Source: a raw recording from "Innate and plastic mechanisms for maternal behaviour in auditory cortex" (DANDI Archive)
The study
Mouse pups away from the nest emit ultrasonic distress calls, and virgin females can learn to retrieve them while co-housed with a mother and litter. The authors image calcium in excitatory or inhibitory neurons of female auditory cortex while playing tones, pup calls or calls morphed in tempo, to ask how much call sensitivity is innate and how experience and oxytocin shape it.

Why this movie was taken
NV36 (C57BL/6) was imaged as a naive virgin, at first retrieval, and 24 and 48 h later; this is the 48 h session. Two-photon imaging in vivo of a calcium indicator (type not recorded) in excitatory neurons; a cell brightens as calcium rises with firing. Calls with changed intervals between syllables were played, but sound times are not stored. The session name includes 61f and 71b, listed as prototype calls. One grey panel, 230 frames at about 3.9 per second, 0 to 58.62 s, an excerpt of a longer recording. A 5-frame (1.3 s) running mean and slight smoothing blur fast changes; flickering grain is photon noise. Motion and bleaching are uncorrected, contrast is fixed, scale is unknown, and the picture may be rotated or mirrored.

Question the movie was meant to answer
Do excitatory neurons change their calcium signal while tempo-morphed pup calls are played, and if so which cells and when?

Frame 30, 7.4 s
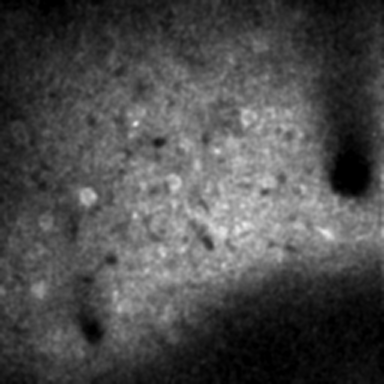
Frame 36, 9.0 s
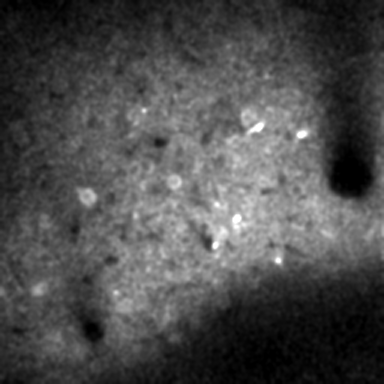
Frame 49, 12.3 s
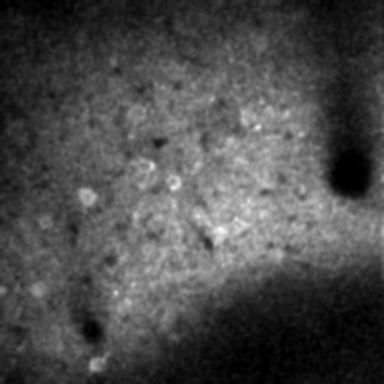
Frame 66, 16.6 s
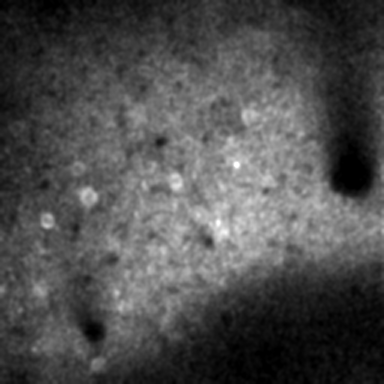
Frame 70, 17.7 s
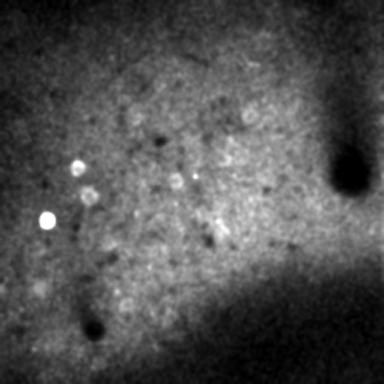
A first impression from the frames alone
Its six bursts alternate between fast, strong, early rises and slow, weaker, later ones. Seen: onsets near 2, 13, 22.5, 33.5, 42.5 and 53.5 s leave gaps that alternate long and short (about 11, 9.5, 11, 9, 11 s). Amplitude and shape alternate too. Bursts 1, 3 and 5 (3, 23 and 43 s) become intense within about 0.5-0.7 s of a faint ring, and the first two saturate. Bursts 2, 4 and 6 (14, 34 and 55 s) build over one to two seconds from an early faint rim and stay weaker. The notes treat the series as one roughly 10 s rhythm. Inference: an even drive with two alternating conditions (for example two sounds, call types or tempos that evoke different latency and strength) could give this pattern. So could burst-to-burst adaptation or an intrinsic alternation. Weaker rises also cross visibility later, so amplitude alternation alone could produce the alternating gaps. Six events are few: strict alternation of five random gaps happens by chance about a quarter of the time, and the cell was picked after the fact.

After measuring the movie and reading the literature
One neuron alternates fast and slow bursts
In one recording, a single neuron in a mouse's auditory cortex gave six bursts on a 40-frame (10.24 s) schedule, switching between strong, abrupt bursts and weaker, slowly building ones, probably because two pup calls were played in turn, though the sound times that would prove it are not stored.

Two tests would decide this case and neither can be run: the sound times are not stored, and only 234 of 840 raw frames are available. What follows concerns one neuron.

It fires six times in 58.6 s, and 6 of 6 bursts follow an alternation. Bursts 1, 3 and 5 jump abruptly to 1032-1415 raw units above baseline; bursts 2, 4 and 6 climb in steps to 597-872. Rise times are 1.0-1.3 s against 2.5-2.7 s. The abrupt rises are as fast as the 5-frame averaging allows, and the slow ones are twice that. Averaging blurs both alike, and display clipping lowers the strong bursts, so neither creates the contrast. Motion was at most 1.4 pixels and did not follow the bursts; neighbours stayed steady. Burst 5 is briefer than the other strong ones, and in never-clipped pixels only the time of peak separates cleanly.

The first reader was wrong on one point. Weak bursts do not begin later; they begin 1-2 frames earlier on a 40-frame grid and climb slowly. The uneven gaps are a threshold effect.

The timing is the strongest evidence. The 3 strong onsets enter at raw frames 285, 365 and 445, exactly 80 apart, and 80 is the best of periods 25 to 99. In the same mouse a day earlier, image alignment predicts the cell's position within 3 pixels. The later template predicts that cell at zero shift (r=0.71), while 0 of 59 other regions reach 0.66 at any shift; circular-shift p=0.013. An external schedule is therefore very likely.

The alternation itself repeats only in part. A day earlier, pre-subtracted peak and largest step split 3 against 3 (p=0.05 each), but absolute peak, mean, rise time, peak time and early fraction do not (p=0.10 to 0.80), and period 40 predicts as well as 80. One off-schedule event favours the split.

The best explanation is a sound response with two calls alternating every 10.24 s. This is inferred from the schedule and from two calls in the session name. A single sound with variable or alternating responses remains possible. Which call does what, and whether tempo matters, is untested. The rest of the field shows no clear locking.

The source paper could not be opened; its abstract makes interval-dependent excitatory responses expected. The nearest paper I opened, PMC4073926, shows call-selective single units in rat cortex, and PMC12976348 shows onset and ramping cells. What remains is one cell with two time courses in one session: a modest example of a known kind.

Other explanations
1. One sound per trial with response alternans, adaptation or ordinary trial-to-trial variability (chance ordering of 3+3). Fits the weak alternation at +24 h. Against: 6 of 6 at +48 h in peak, rise time and step, two calls in the file name. About 0.18.
2. Intrinsic ~10 s rhythm. Against: 3 of 3 strong onsets 80 frames apart to the frame, phase matched the day before within 1 frame. About 0.04.
3. Motion or focus. Against: at most 1.4 px, steady neighbours; small shifts near 12.8 and 53 s overlap 2 of 3 even bursts but not the third. About 0.01.
4. Saturation and the running mean. Clipping covers up to 63-70% of ROI pixels in bursts 1 and 3, 16% in 5, 2-6% in even bursts. It lowers odd peaks, so cannot create the amplitude contrast, and could shorten their apparent rise slightly; burst 5, little clipped, is still fastest. The 5-frame mean blurs both types alike. About 0.01.
5. Two overlapping neurons, one for each burst type. Both halves and the rim follow both; out-of-focus mixing not fully excluded. About 0.05, compatible with the main explanation.

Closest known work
Nearest opened: PMC4073926 (passages): rat A1 units respond reliably and selectively to a subset of natural and temporally transformed ultrasonic calls. Same: call-dependent responses of single cells. Differs: rat, spikes, adult calls, finer time scale.
PMC12976348 (opened, passages): onset-activated and ramping-activated neurons in rat auditory cortex for calls and playback. Same: onset and ramping shapes. Differs: separate cell classes, millisecond scale.
PMC5830453 (opened, passages): pup-call-tagged mouse A1 neurons respond broadly to pup calls. Differs: low selectivity among pup calls, electrophysiology.
PMC11538960 (opened, passages): two-photon at 4 Hz, mouse L2/3 cells mostly selective for one syllable. Differs: juvenile mice, syllables.
PMC8387235 (opened): co-housing study, no matching data in the passages found.
PMC3403242 (abstract only): call discrimination by putative excitatory cells.
Left as new: at most one cell giving two second-scale time courses in alternation in one session.

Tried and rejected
Alternating onset latency: rejected, a threshold effect.
Stable alternation of shape across days: tested and not supported; 2 of 7 measures at +24 h.
Undoing the running mean frame by frame: too noisy and corrupted by saturation, used only for the position of the jump.
Population locking: absent in the main field (57 onsets, p=0.13) and at +24 h (50 onsets, p=0.61); clear only in NV37.
First-retrieval match: different field.
Never-saturated pixels: only the peak-time split is clean.

